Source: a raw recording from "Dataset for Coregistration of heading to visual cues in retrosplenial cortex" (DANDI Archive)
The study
The authors ask how retrosplenial cortex aligns the sense of heading with visual landmarks. Awake, head-fixed mice walk on the floor of an air-floated circular chamber with visual cues on its wall. A motor turns the chamber, so heading relative to the cues changes while the head stays still.

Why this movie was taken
It is one of many recordings, not chosen for what it shows, from a session with identical cues on opposite walls (female mouse SKKS091). Excitatory neurons express GCaMP6s (Slc17a7-Cre), which brightens when a neuron fires; cell bodies and neuropil are imaged by two-photon microscopy through a cranial window. One greyscale fluorescence panel, 1.82 µm per pixel (about 690 µm across). The clip is an excerpt: 180 frames, each averaging 3 raw frames (about 0.3 s), 0 to 53.7 s, binned 2x2 and lightly smoothed, with fixed contrast and no motion or bleaching correction by the preparers. The chamber is still from 0 to 3.8 s, then turns at about 20 degrees/s to the end; full turns are completed at 21.7 and 39.4 s. Whether the lights were on is not recorded. The picture may be rotated or mirrored.

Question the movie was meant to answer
Does the activity of individual retrosplenial neurons vary with the mouse's heading relative to the two identical cues, and if so, how?

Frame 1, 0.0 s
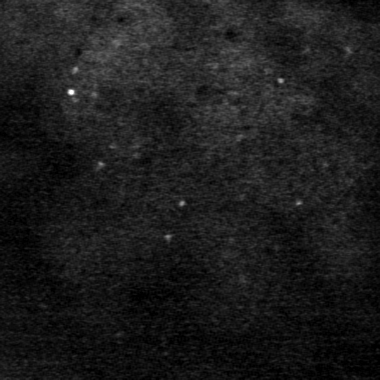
This is retrosplenial cortex in an awake mouse, where excitatory neurons combine visual landmark input with heading signals from thalamus and hippocampal-region circuits. Spiking opens calcium channels, and GCaMP6s brightens as calcium binds. Because its signal takes a second or more to fade, brightness reports recent firing rather than single spikes.

The head is fixed, so turning the chamber changes heading relative to the cues without the vestibular signals of a real head turn. The identical opposite cues make the scene ambiguous. A neuron driven by either cue's view should fire twice per turn, about 9 s apart here, whereas one that keeps the two directions distinct should fire once, about every 18 s. Earlier work in freely moving rats found both kinds of cell in retrosplenial cortex.

The chamber is still now, so heading is constant, and the network looks sparsely active. About half a dozen compact spots roughly 10 µm across, the size of cell bodies, stand out, one much brighter than the rest, above a dim haze of neuropil. Most neurons are too dim to resolve, and the small dark gaps are probably vessels. One frame cannot separate cells that are firing from cells with high resting fluorescence, so this serves as a baseline.

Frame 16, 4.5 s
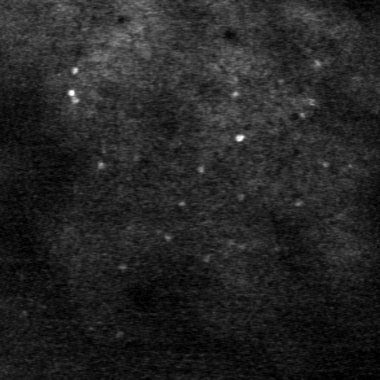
Retrosplenial neurons change their firing even at constant heading: most of this interval precedes the turn at 3.8 s. The brightest cell at baseline fades gradually over about 4 s, while a neighbour about 40 µm away flares by 1.5 s and declines slowly after about 2 s. Such opposite changes in close neighbours point to separate bursts of firing rather than tissue movement, and show that the first cell's brightness was activity, not just high resting fluorescence. A third neuron, well away from this pair, climbs from about 2.4 s and is strongest at 4.5 s, so its rise began before the turn. Locomotion, arousal or internally generated activity could drive these changes.

Just after turn onset the network begins to switch on together. Between 4.2 and 4.5 s the neuropil brightens by about 15% across the whole field, the first cell leaps from dim to intense, the cell touching it brightens, and several weaker cells appear. The tissue moves less than 1 µm, so this is calcium rather than refocusing. In visual cortex, neuropil signals are shared over at least 200 µm (PMC5519560), so a common drive is likely: visual motion, a startle or the mouse's own stepping. With only about 14 degrees turned, heading tuning cannot yet be judged; responses must recur at the same heading on later turns.

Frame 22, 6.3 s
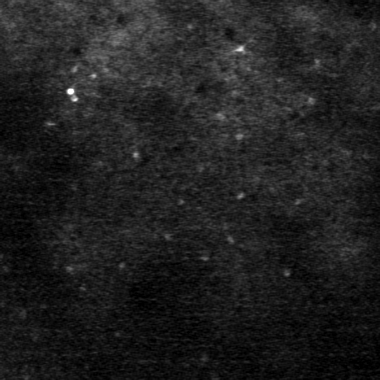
The shared surge at turn onset peaks and subsides, and different retrosplenial neurons carry the activity as the chamber turns from about 14 to 50 degrees. By 4.8 s the neuropil is nearly 30% above its level in the still chamber, with more than 20 cells rising since 4.2 s and hardly any falling, and it is almost back to that level by 6.3 s. The third neuron, which began firing before the turn, fades steadily from 4.5 s, much as GCaMP6s does once spiking slows. Another neuron, faint at 4.5 s, lights up by 4.8 s, is strongest around 5.1 to 5.4 s and is dimmer by 6.3 s, which suggests a brief burst. The touching pair stays bright, so at least its brighter cell is probably still firing, while the neighbour about 40 µm away dims further.

From about 5.1 s a tapered structure with thin extensions appears and brightens, probably a soma with dendrites or a stretch of dendrite. The tissue moves about 2 µm only at 5.1 s, after the surge peaks, so movement did not create it.

Staggered activity is what heading tuning would produce, but a shared burst of arousal or locomotion that different neurons join and leave would look similar. The brief responder offers a test: firing again near 13.7 s would suggest response to either cue; only near 22.6 s, a single heading.

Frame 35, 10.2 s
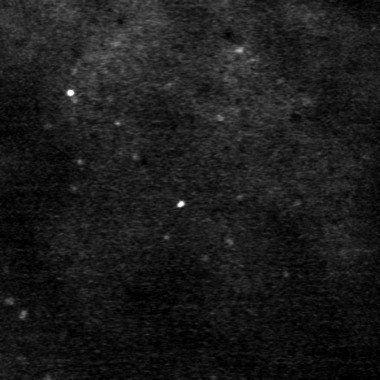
Activity passes to another retrosplenial neuron as the chamber turns from about 50 to 128 degrees. A cell near the middle of the field, faint at 6.3 s, brightens by 8.4 s and is intense from 9.0 to 10.2 s, which suggests a sustained burst. The tapered structure stays bright from 6.9 to 9.0 s and then fades. It looks compact at its peak, so it is more likely a soma than a dendrite. Two weaker cells near the field's edge appear by 9.6 s.

The brightest cell stays lit for more than 100 degrees while its touching partner dims. This argues against narrow heading tuning, but only mildly: the cell sits at the display's ceiling throughout, so ups and downs above that level, or a slow decay from a very high peak, would not show.

The tissue shifts about 7 µm around 8.4 s and is back by 9.3 s; small vessel-like gaps blur meanwhile and one steady cell vanishes and then returns, as expected if the focal depth changed. The middle neuron keeps brightening after the tissue returns, so motion alone cannot explain it. Activity again near 17.3 to 18.5 s would suggest a response to either cue; only near 26.2 to 27.4 s, a single heading.

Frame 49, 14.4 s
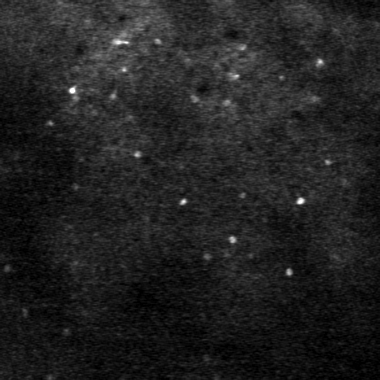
Activity in retrosplenial cortex moves on again and then broadens as the chamber turns from about 128 to 212 degrees. The middle neuron stays intense until about 13.2 s, then dims, so its burst spanned nearly 100 degrees and its repeat window extends to about 22 s (either cue) or 31 s (one heading). The two weak edge cells fade too. A neuron barely visible at 10.2 s lights up by 12.9 s and keeps brightening, another below it climbs more gradually, and a third peaks around 12 s. A thin process, probably a dendrite, appears by 11.7 s.

Between 13.8 and 14.4 s many cells and the neuropil across the field brighten nearly together, the neuropil by about 20%. Such shared recruitment suggests arousal or movement more than individual heading preferences. The tissue moves about 6 µm over the same time, so refocusing probably contributes for some cells.

The opposite cue now gives the view from about 5 s. The early brief responder relights in exactly its old place at 14.4 s, close to its either-cue time of 13.7 s. It does so inside the shared recruitment, as its first burst did at turn onset, so a common arousal or movement drive explains both about as well as the cue does. The brightest cell still sits at the display's ceiling beyond a half-turn, weak evidence against narrow tuning.

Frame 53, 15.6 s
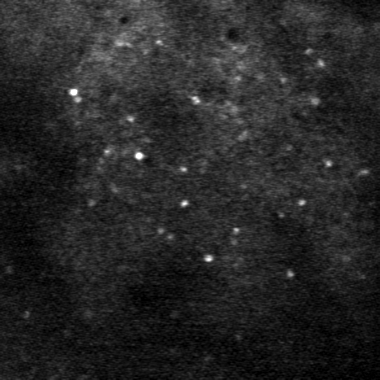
A shared rise in retrosplenial activity continues while brain movement briefly hides part of it, as the chamber turns from about 212 to 236 degrees. At 15.0 s the persistent bright neuron loses much of its light and two other cells across the field dim sharply; all recover by 15.6 s. GCaMP6s cannot clear and refill that fast in separate cells, small vessel-like gaps blur at the same moment, and the tissue jumps 4 to 5 µm as they return, so these neurons slipped out of focus, perhaps as the mouse stepped or braced.

The neuropil nevertheless climbs through this excursion, gaining nearly another 20% between 14.4 and 15.6 s across the whole field. A passing loss of focus would not produce a steady rise, so the broad recruitment is mostly real activity, probably tied to the same bout of movement or arousal.

Single cells add to it. The early brief responder, one of the cells that dropped out, returns much brighter, and the weak neuron near the lower middle of the field strengthens over 15.3 to 15.6 s. Another neuron appears by 14.7 s, before the jump, and remains visible after it, although its peak at 15.0 s may be inflated by focus. An elongated process and several cells fade, but a net depth change could hide them. None of these responses can yet be assigned to a heading.

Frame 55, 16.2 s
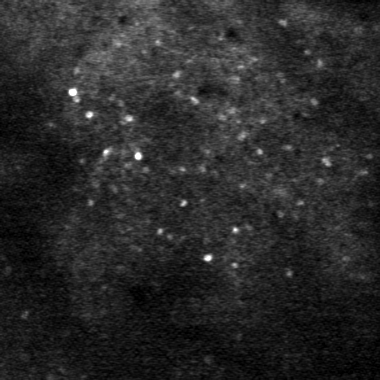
Retrosplenial activity reaches a field-wide peak as the chamber turns from about 236 to 248 degrees. The neuropil is brightest at 15.9 to 16.2 s, about 55% above its level at 13.8 s, and dozens of neurons brighten together. The clearest, about 50 µm from the bright touching pair, is not visible at 15.6 s, faint at 15.9 s and strong at 16.2 s. This stepwise rise fits GCaMP6s filling during a burst. A tapered cell also strengthens, and several weaker cells emerge across the field, including one beside a vessel-like gap.

Sideways movement is only 1 to 2 µm, and the small vessel-like gaps have regained the sharpness they had at the start, so the tissue is back near its usual depth. Some cells that were clear only during the jump fade as depth settles, but the broad recruitment is probably real firing. On an air-lifted platform, locomotion raises neuronal calcium in somatosensory cortex (PMC10278990), so stepping or arousal is a likely shared drive here too.

The new neuron gives a test: brightening again near 25 s would suggest a response to either cue, and only near 34 s a single heading. A cell recruited by the shared surge need not prefer this heading at all.

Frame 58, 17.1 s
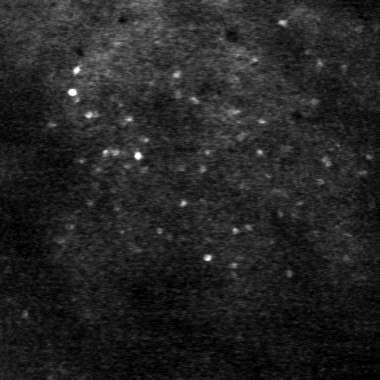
The shared surge in retrosplenial cortex begins to subside while one neuron joins late, as the chamber turns from about 248 to 266 degrees. The neuropil loses about a sixth of its brightness. A neuron about 40 µm from the brightest cell is faint at 16.2 s, rises slightly by 16.5 s, and is strong from 16.8 s, as expected when a burst fills GCaMP6s with calcium. It sits in exactly the place of the neighbour that flared while the chamber was still, so it is almost certainly the same cell and has now fired at two very different headings, which a single narrow preference cannot explain.

The neuron that lit up at 16.2 s stays bright at 16.5 s and then dims, consistent with a short burst. The tapered cell also dims, and a weaker cell appears beside each of them.

The brightest cells persist, though the display's ceiling could hide a decline in them. The tissue is steady by the end and the cells change at different times, so firing and calcium clearance explain this better than depth. The late neuron's repeat test falls near 25.7 s (either cue) or 34.7 s (one heading).

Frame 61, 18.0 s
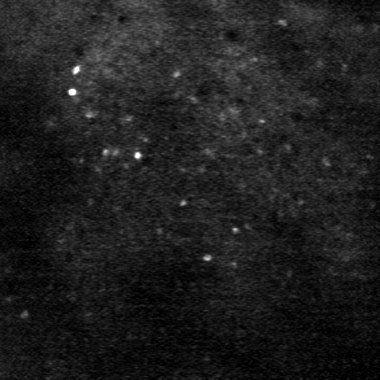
Retrosplenial activity becomes sparser as the chamber turns from about 266 to 284 degrees, with no clear new burst. Neurons recruited around 16.2 s fade together, including the one about 50 µm from the brightest cell and the lower-middle neuron, while the neuropil falls almost to its usual level. The recruited cells lose half their light over roughly 1.5 to 3.5 s, each at its own pace. In other cortical recordings GCaMP6s signals halve in about 0.5 to 1.8 s (PMC4177405), so this is calcium clearing after spiking slows, with some cells firing on. The tissue moves less than 1 µm and the vessel-like gaps stay sharp, so depth plays little part. The shared rise and fall, spanning about 4 s, probably marks a brief locomotor or arousal episode.

The neuron about 40 µm from the brightest cell stays intense, as do that cell and one other, so these three probably kept firing, or began with enough calcium to mask a decline. The middle neuron's either-cue window has opened, but that neuron only keeps fading and no cell near the field's centre has flared; the window runs to about 22 s.

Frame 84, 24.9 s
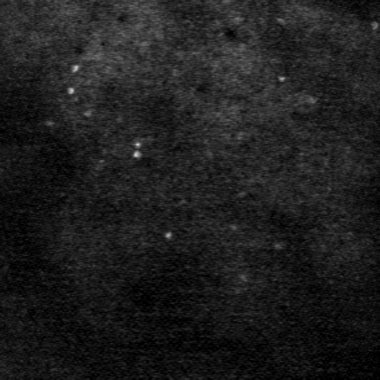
Retrosplenial activity passes to a new set of neurons as the chamber completes its first turn and reaches about 64 degrees into the second. The brightest cell dims after 20.4 s and its neighbour 40 µm away after 22.5 s, so long-lasting firing is winding down. The neuron about 50 µm from the brightest cell that burst at 16.2 s climbs again by 20.4 s, peaks near 22.5 s and is weak by 24.9 s. It peaked well before its either-cue time of 25 s, arguing against a clean half-turn repeat.

A lower neuron strengthens from 19.2 to 22.5 s and, despite a dip, remains active. Another lights up beside the third bright cell between 23.7 and 24.9 s. The third bright cell is the brief responder from the first turn; it passes its one-heading time near 22.6 s while only fading, with no fresh burst. The tissue stays steady until a drift of about 2 µm near 24.5 s, so these differing responses are mainly firing changes.

No flare at the middle neuron's spot fills its either-cue window, so single-heading tuning remains possible, as does unrelated activity.

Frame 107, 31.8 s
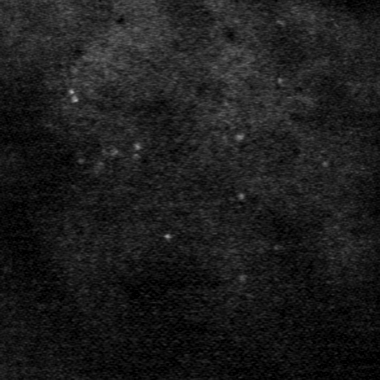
Firing passes back to the brightest retrosplenial neuron and then to close neighbours as heading goes from about 64 to 205 degrees. That neuron is intense from 25.2 to 27.9 s, while the one 40 µm away fades, with no new burst at its either-cue time. The touching partner is faint at 27.0 s, clear by 27.6 s and strong by 29.4 to 30.6 s, while the brightest cell declines. The partner's early bright spell was near 0 to 50 degrees, so the two do not share a heading.

A neuron 40 µm from the third bright cell also flares by 27.6 s, joined by weaker cells beside it. Many of these cells dim over several seconds to 31.8 s as another neuron brightens. The tissue hardly moves from 28 s and the neuropil is steady, so these are separate changes in firing, not refocusing or a shared surge.

The middle neuron's one-heading window, 26.2 to about 31 s, passes without a flare: its spot stays dark while a different neuron about 110 µm away strengthens. Having failed at both repeat times, it shows neither half-turn nor full-turn repetition so far.

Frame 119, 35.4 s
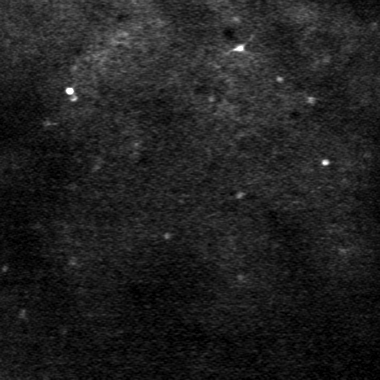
Retrosplenial activity first thins, then passes to widely separated neurons as heading goes from about 205 to 279 degrees. A tapered neuron beside a vessel-like gap brightens stepwise from 33.0 s, and by 35.4 s its soma and short processes shine, as expected when a burst fills them with calcium. A neuron across the field climbs from 32.4 s and is most intense at 35.4 s. The brighter cell of the touching pair flares between 34.2 and 34.8 s while its partner rises much less, so focus alone cannot explain it.

The tapered neuron lies in the same place as the tapered structure that fired from about 5 to 9 s, near 25 to 110 degrees of the first turn. It stayed dark over those headings on the second turn and now fires near 230 to 280 degrees, so a single fixed heading does not describe it. No comparable burst appears about 40 to 50 µm from the pair near 34 to 35 s, weakening single-heading tuning for those two earlier responders.

The neuropil rises about 10% by 35.4 s, and a lower cell nearly vanishes at 34.8 s, when the tissue moves about 3 µm, and then partly returns. A small depth shift therefore contributes, perhaps with stepping or arousal.

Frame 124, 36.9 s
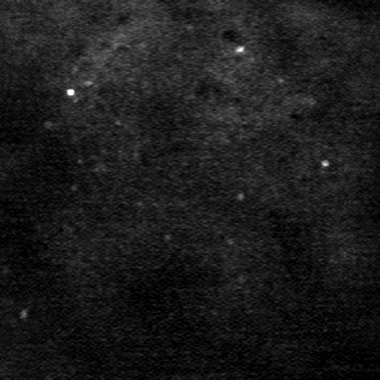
Retrosplenial activity becomes sparser as heading goes from about 279 to 309 degrees, with only weak, brief recruitment. The tapered neuron's soma stays lit but dims as its processes fade unevenly. Its firing has probably slowed, since calcium clears faster from thin dendrites than from the soma, although a slight depth change could also hide the processes. The bright cell across the field declines more gradually, while the intense member of the touching pair persists, so it is probably still firing.

A neuron about 35 µm from that pair emerges at 36.0 s, is clearest at 36.3 to 36.6 s and is fading by 36.9 s. It is not the neighbour that burst from 266 degrees on the first turn, which lies about 35 µm further on and stays dim here. The case against single-heading tuning for that neighbour therefore stands. The newcomer showed only a weak glow from about 17 to 18.5 s, near the same headings, so its own preference is untested.

The touching partner and several scattered cells fade within about 0.6 s. With sideways drift of only about 2 µm, a small focus change probably contributes to that loss.

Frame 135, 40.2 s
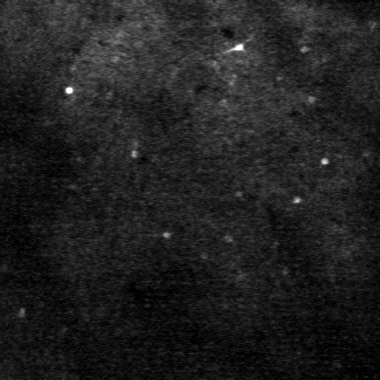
Retrosplenial activity stays sparse through most of this interval, then broadens as heading goes from about 309 degrees, past the end of the second turn, to about 16 degrees. The tapered neuron beside the vessel-like gap brightens again by 38.1 s while the other bright cells change little, which suggests renewed firing. It has now been active for about 100 degrees, weakening the case for a narrow single-heading response.

By 39.6 s several faint neurons brighten together, but the bright cell across the field dims and recovers by 40.2 s. The tapered neuron looks rounder at 39.6 s, then shows long processes at 40.2 s. In a close pair, one cell fades as its neighbour about 15 µm away appears. These swaps are too fast for GCaMP6s clearance alone, so depth movement, perhaps from stepping, probably drives many of them.

One lateral neuron, barely visible at 39.0 s, climbs through both later frames, making it a better candidate for a true burst.

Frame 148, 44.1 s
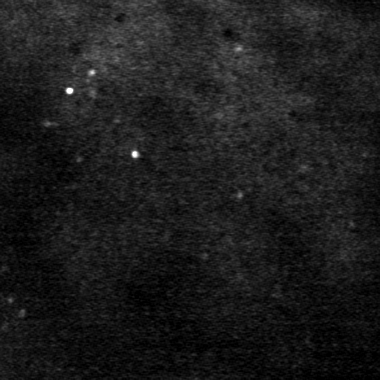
Two retrosplenial neurons fire as most others fall quiet, while heading goes from about 16 to 95 degrees. One, dim at 40.2 s beside a fainter neighbour about 20 µm away, is intense by 40.8 s and stays so for over 3 s, which suggests sustained firing. It is the brief responder of the first turn, in exactly the same place, and its burst again begins near 20 degrees. That would fit one heading, but it made no fresh burst there on the second turn, near 22.6 s, and on the first turn it also lit near 210 degrees. Its bursts begin when the tissue moves or the neuropil brightens, as now, by about 15%, so arousal or stepping is a strong alternative.

The other neuron, about 50 µm from the persistent bright cell, appears by 40.8 s, is strongest around 42.0 s and then dims slowly. A weaker cell within about 5 µm of it glowed near 6 s, at a similar heading, but nothing showed there near 24 s, so any heading preference is unreliable.

The tapered neuron loses its processes before its soma, and several cells across the field fade over about 2 s, fitting GCaMP6s clearance as spiking slows. Two weaker cells vanish within 0.6 s, probably through refocusing.

The intense neuron would flare again near 50 s if either cue drives it; its single-heading return falls after the clip ends.

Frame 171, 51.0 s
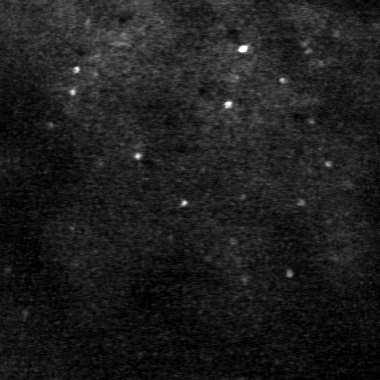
Retrosplenial activity passes from a sparse set of neurons to a broader one as heading goes from about 95 to 236 degrees. The middle neuron of the first turn, recognised by its position, fires again from about 45.0 s, near 112 degrees, and stays visible. Its first burst also began near this heading, at about 92 degrees, but its spot stayed dark at these headings on the second turn. Firing on two turns of three is at best unreliable tuning to one heading.

The tapered neuron beside the vessel-like gap is intense by 46.5 s, near 144 degrees, and remains so. It starts some 85 degrees earlier than last turn, further evidence against narrow tuning. A neuron about 40 µm from the persistent bright cell climbs from about 47.4 s, before the tissue moves much, and again at 51.0 s while that cell dims. Another, faint at 49.8 s, is strong by 51.0 s, suggesting a new burst.

The neuron that became intense at 40.8 s has faded by 48 s, then returns to the display's ceiling at 50.1 to 50.4 s, close to its either-cue time. The tissue slides about 8 µm just then and other cells flicker with it, and the neuron stayed dim half a turn before its 40.8 s burst, so this is weak support for an either-cue response.

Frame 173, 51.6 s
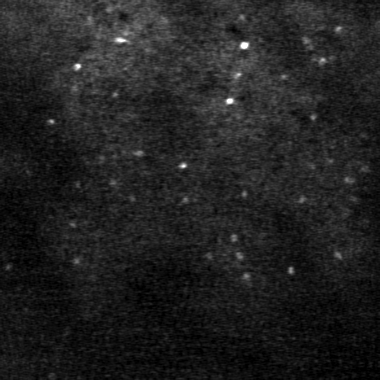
Brain movement drives most of this fast turnover in retrosplenial cortex as heading goes from about 236 to 248 degrees. The tissue slides about 6 µm, mostly after 51.3 s, small vessel-like gaps blur, and at least five neurons spread across the field lose much of their light within 0.6 s, faster than GCaMP6s usually clears. Many dim neurons appear over the same interval, as expected if a different depth came into focus. One of two cells about 40 µm apart nearly vanishes while the other stays bright, so the previous note's opposite changes around such a pair may not exclude focus.

Two newcomers, a central neuron barely visible at 51.3 s and bright at 51.6 s, and an elongated cell or process that brightens in steps, were both also brightest near 15.0 s, when the tissue last slid this way. Depth is therefore the simplest explanation, though each may have been active too.

Neuropil across the field brightens by about 13% during the interval, so a shared rise in activity is probably starting under the motion. Similar recruitment occurred near 248 degrees on the first turn, but not at this strength on the second. Movement or stepping recurring at this chamber angle could mimic heading tuning, so the coincidence is weak evidence.

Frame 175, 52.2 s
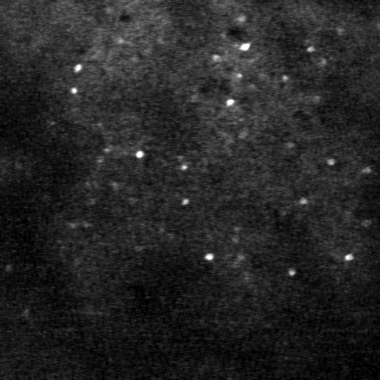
A shared surge of activity grows in retrosplenial cortex as the brain settles, while heading goes from about 248 to 260 degrees. The neuropil gains nearly another 15% across the whole field. Four widely spaced neurons, faint or unseen at 51.6 s, become intense by 52.2 s, while many of the dim cells that had just appeared fade. Dark, vessel-like gaps regain the sharpness they have through most of the clip, so the focal plane has returned to its usual depth, with sideways drift of only about 2 µm. The returning depth explains cells that were bright before the jump. It cannot explain a neuron near the field's edge that was dim at the usual depth before, which points to new firing.

One bright neuron appears as a cell about 20 µm away fades, a swap that fits refocusing. Another of the four lies about 40 µm from a steadily bright cell. It is the long-lasting brightest cell, which nearly vanished by 51.6 s, and its quick return suggests it was still calcium-loaded but out of focus.

The elongated newcomer loses about half its light within 0.6 s as the depth returns, as expected of a structure seen only at the other depth. The central newcomer stays visible, but dims slightly.

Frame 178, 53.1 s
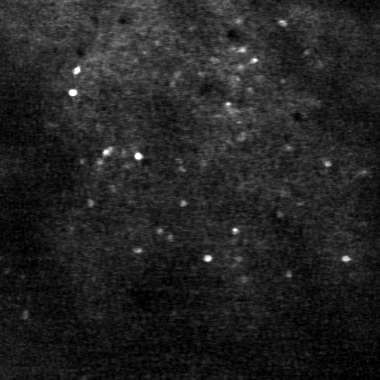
Activity in retrosplenial cortex shifts to new neurons as heading goes from about 260 to 278 degrees, with firing and focus changes mixed. A cell about 60 µm from a steadily bright neuron, and another in the lower centre, are faint at 52.2 s and climb to 53.1 s, as expected when bursts fill GCaMP6s with calcium. The tissue jumps about 5 µm at 52.5 s but then holds within about 2 µm while both keep rising, and the vessel-like gaps stay sharp. Both also brightened in the surge near 250 degrees of the first turn, the second only weakly, yet neither did so on the second turn, so membership of a shared surge describes them better than heading.

Two of the neurons that had just become intense fade stepwise over the same 0.9 s. This fits either calcium clearing after a short burst or tissue moving out of focus.

The reappearing cell in the 40 µm pair is the brightest cell of the clip, and it keeps brightening. Its partner is the neighbour that flared in the still chamber and burst near 266 degrees on the first turn. That neighbour is intense again near this heading, but it has been bright since about 234 degrees and showed no comparable burst on the second turn.

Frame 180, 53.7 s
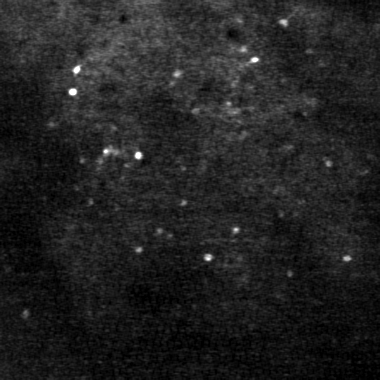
The shared surge in retrosplenial cortex eases as heading goes from about 278 to 290 degrees, although a few neurons still brighten. The neuropil falls slightly across the field. One neuron, lying between the bright 40 µm pair and a cell with a short process, climbs over both frames, which suggests a burst, and the cell with the process also brightens. Both glowed in the first turn's surge and stayed dim at this heading on the second turn. Several weak cells nearby fade within 0.3 to 0.6 s, so a small depth shift probably contributes, although sideways drift is only 1 to 2 µm.

The neuron about 60 µm from the steady cell dims slightly, so its burst may already be ending, while the one in the lower centre holds its level. Both members of the 40 µm pair stay intense.

The clip ends with staggered, often broad firing organised more by shared surges than by heading, and no neuron I could follow showed a clean repeat every half or full turn. Fewer than three turns can neither establish nor exclude heading tuning; that needs motion-corrected traces over many turns.

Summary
Retrosplenial excitatory neurons combine visual landmarks with heading signals. Their spikes let in calcium, which GCaMP6s reports for a second or more. While the chamber was still (0 to 3.8 s), two neurons 40 µm apart already changed in opposite directions. During turning, sparse, staggered firing was punctuated by shared surges, in which many cells and the neuropil of the whole field brightened together: about 30% just after turn onset (4.5 to 5.5 s), nearly 50% at 14 to 17 s and 30% at 51.5 to 53.5 s, with smaller ones near 8.7, 35 and 40 s. Each died away over seconds, or was easing at the end. Between surges single neurons fired for several seconds, such as a central neuron from 8.4 to 13 s.

Brain movement accompanied most surges. It took cells briefly out of focus near 8.4, 15.0 and 51.6 s, when small vessel-like gaps blurred. But neuropil rose before the tissue moved at turn onset, and stayed high after focus returned at 15.6 and 52.2 s, so the surges are mostly real activity. Stepping or arousal probably drives them; neither was recorded here. In another recording of the same field in this mouse the brain stayed almost still through turning and no large surge appeared.

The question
This movie does not answer it. Individual neurons clearly change their activity, but dependence on heading is not shown. Matched by position after alignment, no neuron repeats cleanly every half turn (either cue) or full turn (one heading), and across cells activity does not resemble itself half or one turn later. The central neuron fired near 90 to 190 degrees on the first turn and from 112 degrees on the third, but stayed dark there on the second. Another neuron burst near 20 degrees on the first and third turns and near 210 degrees on the first, but made no fresh burst at either heading on the second; its bursts began with movement or surges. The brightest cell was intense at 205 degrees on the first and third turns and dim on the second. The two largest surges during turning fell near 240 to 260 degrees on the first and third turns, so a shared state can mimic heading tuning. There are fewer than three turns, in one direction, with unknown lighting, and the brightest cells often exceed the display range. Motion-corrected traces over many turns, with running measured, are needed.

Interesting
1. Two groups of cells recur for different reasons. Some, including a central neuron and an elongated process, are brightest at 15.0 and 51.6 s, when focus is lost, and probably lie at another depth. Others light together at 16 to 18 s and 53 s at the usual depth; 20 cells are bright in both, against about 8 expected by chance, so they look like an ensemble recruited by surges. I am confident of the recurrence, fairly confident of the causes. A calcium-independent red label, a depth stack and body video would test it.

2. Two touching neurons swap activity. From 27 to 31 s, with the tissue steady, one brightens severalfold as the other fades; at 34.2 to 34.8 s the other leaps while the first rises little. They may receive different inputs despite their closeness. I am confident that their firing differs. Volumetric imaging over many turns would test whether heading explains it.

3. The neighbour 40 µm from the brightest cell flared with the chamber still, again from 16.8 to about 24 s and again from 51 s, always in the same place. Locomotion or arousal may drive it. The match is secure, the cause a guess. Recording running and pupil size in a still chamber, lit and dark, would test it.

